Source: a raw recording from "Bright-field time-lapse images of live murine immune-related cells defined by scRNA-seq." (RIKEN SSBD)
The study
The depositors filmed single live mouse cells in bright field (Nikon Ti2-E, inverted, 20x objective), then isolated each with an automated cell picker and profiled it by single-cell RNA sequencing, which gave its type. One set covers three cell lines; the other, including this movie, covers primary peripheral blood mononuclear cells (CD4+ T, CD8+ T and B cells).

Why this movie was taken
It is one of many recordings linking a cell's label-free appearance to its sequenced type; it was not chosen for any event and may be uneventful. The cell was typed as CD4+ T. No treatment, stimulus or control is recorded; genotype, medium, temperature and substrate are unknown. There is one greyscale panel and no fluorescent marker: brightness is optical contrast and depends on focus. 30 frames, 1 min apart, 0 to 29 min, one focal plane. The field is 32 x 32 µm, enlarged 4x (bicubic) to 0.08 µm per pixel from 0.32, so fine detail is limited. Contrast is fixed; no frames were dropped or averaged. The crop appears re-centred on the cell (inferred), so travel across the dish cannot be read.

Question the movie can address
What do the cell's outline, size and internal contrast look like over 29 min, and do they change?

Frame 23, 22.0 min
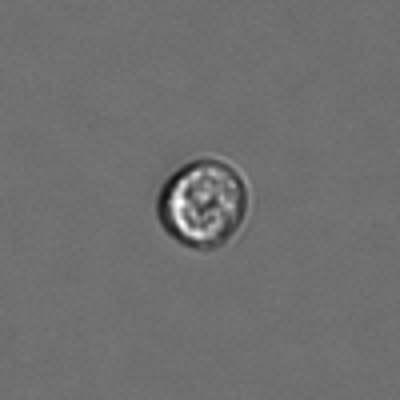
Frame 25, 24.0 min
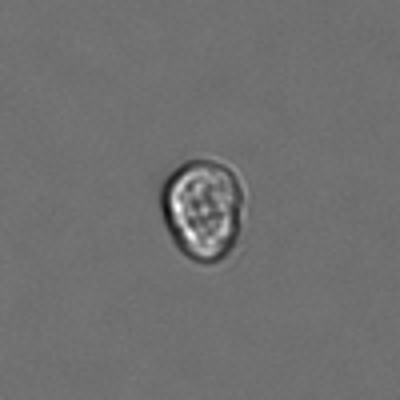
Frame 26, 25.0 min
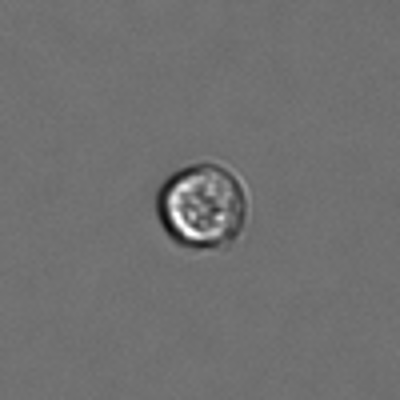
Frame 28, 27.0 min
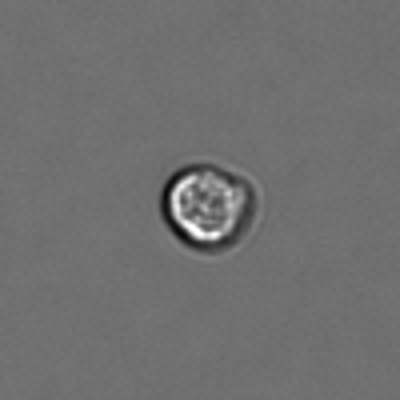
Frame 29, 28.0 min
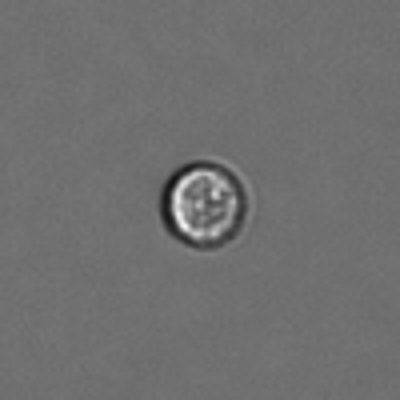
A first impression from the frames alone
The bulging site seems to travel about half way round the cell over 5 min, in one direction. The notes treat these frames as separate events. In order, the main irregularity is a blunt corner on the dark-rimmed flank (22 min), a clear-filled corner slightly further round (23 min), the egg's tapered end (24 min), a dark notch beside a crescent (25 min), a broader crescent (26 min) and a lobe on the opposite flank (27 min). Judged by eye, each step goes the same way. The rough corner and lobe of 16 and 17 min, followed by the step of 19 min, drift loosely in the same direction, though 20 min does not clearly continue it. Blebs that propagate around the periphery ('circus movements') are known in other rounded, weakly attached cells. A travelling zone of weak cortex would link several deformations into one process. A bulge carried by a cell spinning on its vertical axis would look the same. Six positions picked by eye, with changing morphology, could also line up by chance.

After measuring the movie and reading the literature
T cell bulges not shown to travel round
A blood T cell keeps changing shape, and its small bulges over five minutes can be joined into a march round the cell, but equally good marches appear in scrambled frames and in a nearly still cell, and one picture a minute is probably too slow to follow a bulge.

In 0 of 4 measured cells, this one included, is a travelling bulge shown beyond chance. The decisive test, filming every few seconds with surface marks, cannot be run on these data.

This CD4+ T cell keeps its size (outlined area 41.5 ± 1.7 um2) but changes shape in most frames. From 22 to 27 min all six reported features are real and, by eye, run anticlockwise. They are different kinds of feature: corners, a taper, a notch, a crescent, a lobe.

Measured, the largest bulge jumps between 70, 215, 280, 165, 305 and 345 deg, and only frames 24 and 25 clearly exceed the fluctuation of a nearly static B cell. One result favours the reader: admitting all peaks above 0.05 um and allowing the bulge to pause, frames 23-28 contain a chain 195, 215, 280, 345, 345, 345 deg. It vanishes at 0.08 um or if every step must move. The cell shows about two peaks per frame, however, and 86% of shuffled frame orders contain at least one such chain; the B cell, where nothing visibly travels, has three. A chain is thus poor evidence.

Tests that do not rely on picking agree. Diagonal bands are absent in the whole movie (p 0.19-0.92) and in the window (p 0.30-0.98, or 0.15-0.40 when only anticlockwise motion is allowed). The outline has no memory from one minute to the next (0.05) and no preferred direction. The band test finds 20 of 20 injected bulges of 0.45 um but 4 of 20 of 0.15 um. A steady large bulge is unlikely; a faint or changing one is not excluded.

Published blebs in Arp3-depleted mouse T cells grow in 19 s and shrink in 32 s. If these bulges are similar, which is untested, a bulge can come and go between frames. A consistent slow in-plane spin finds no support in the interior texture; tumbling remains possible.

Could the imaging create it? One-minute sampling can make separate bulges look like motion, a single focal plane hides bulges above and below, the re-centred crop removes travel, and oblique contrast changes how each side looks. There is no projection or frame averaging, and enlargement adds no detail: 0.3 um is one camera pixel.

Neither the record nor the one search for a paper reports this. The nearest opened work is T-cell blebbing after Arp3 loss. Travelling cortical waves are known in mouse blastomeres. Seen: repeated bulging in 3 of 3 measured CD4+ cells. Inferred: independent transient bulges. Not demonstrated: one site moving round the cell.

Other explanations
(1) Circulating weak cortex (circus movement), about 10%. For: eye order, the 215 to 280 deg step, and the 150 deg low-threshold chain. Against: no band, direction bias or excess of chains in 1 of 1 movie. Not excluded below about 0.3 um, if shape changes, or if faster than the frame rate allows.
(2) Spin or tumbling carrying a bulge, about 10%. Slow spin about the vertical axis is disfavoured: interior-texture match between successive frames averages 0.315 versus 0.259 for unrelated frames (95th percentile 0.424), steps 12, 84, -48, -30, -51 deg; imposed 40 deg recovered as 39 deg at 0.84. The control is one frame rotated without added change, so it is an easy one. Tumbling out of plane is not excluded.
(3) Optics as sole cause, about 5%. Fixed dark-left, pale-right contrast and focus change how a bulge looks. Against: frame 25 has aspect ratio 1.28, neighbours 1.10 and 1.07, a real outline change.

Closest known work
Nearest opened: PMC7028084 (passages). Same: transient bulges of primary mouse T cells in bright field. Differs: Arp3-depleted cytotoxic T cells, blebs at the leading edge (19 s out, 32 s back, about 3 um), controls without blebs; no travelling bleb in the passages read. 
PMC8982894 (passages): contraction waves travel round mouse blastomeres, period 80-150 s. Same: deformation going round a rounded cell. Differs: large embryonic cells, periodic and resolved.
PMC4632591 (passages): model paper; blebs expand in 10-30 s, retract over 1-2 min.
PMC3989058, PMC9337749 (passages): bleb reviews; the word 'circus' gave no passage. PMC7817837 (word search): no match.
Papers on circus movements themselves were not found; their existence is recalled, not checked. What is left as new: nothing demonstrated.

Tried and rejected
Threshold mask leaked at the pale rim; a stiff edge fit cut narrow bulges and was loosened, but still clips the frame 21 spike and misses the frame 26 notch. Gap readout noisy. One script failed. A uniform-angle chance model (30% with two irregularities per frame, 90% with three, 1.5% with one) is superseded by shuffling the measured peaks. Other measurements near threshold: B-cell gap lag-1 correlation 0.17 (just above its shuffled range, 0.16) and direction asymmetry p=0.053; plate5_54 gap band p=0.097; none is in the main movie and none survives allowance for the number of tests.

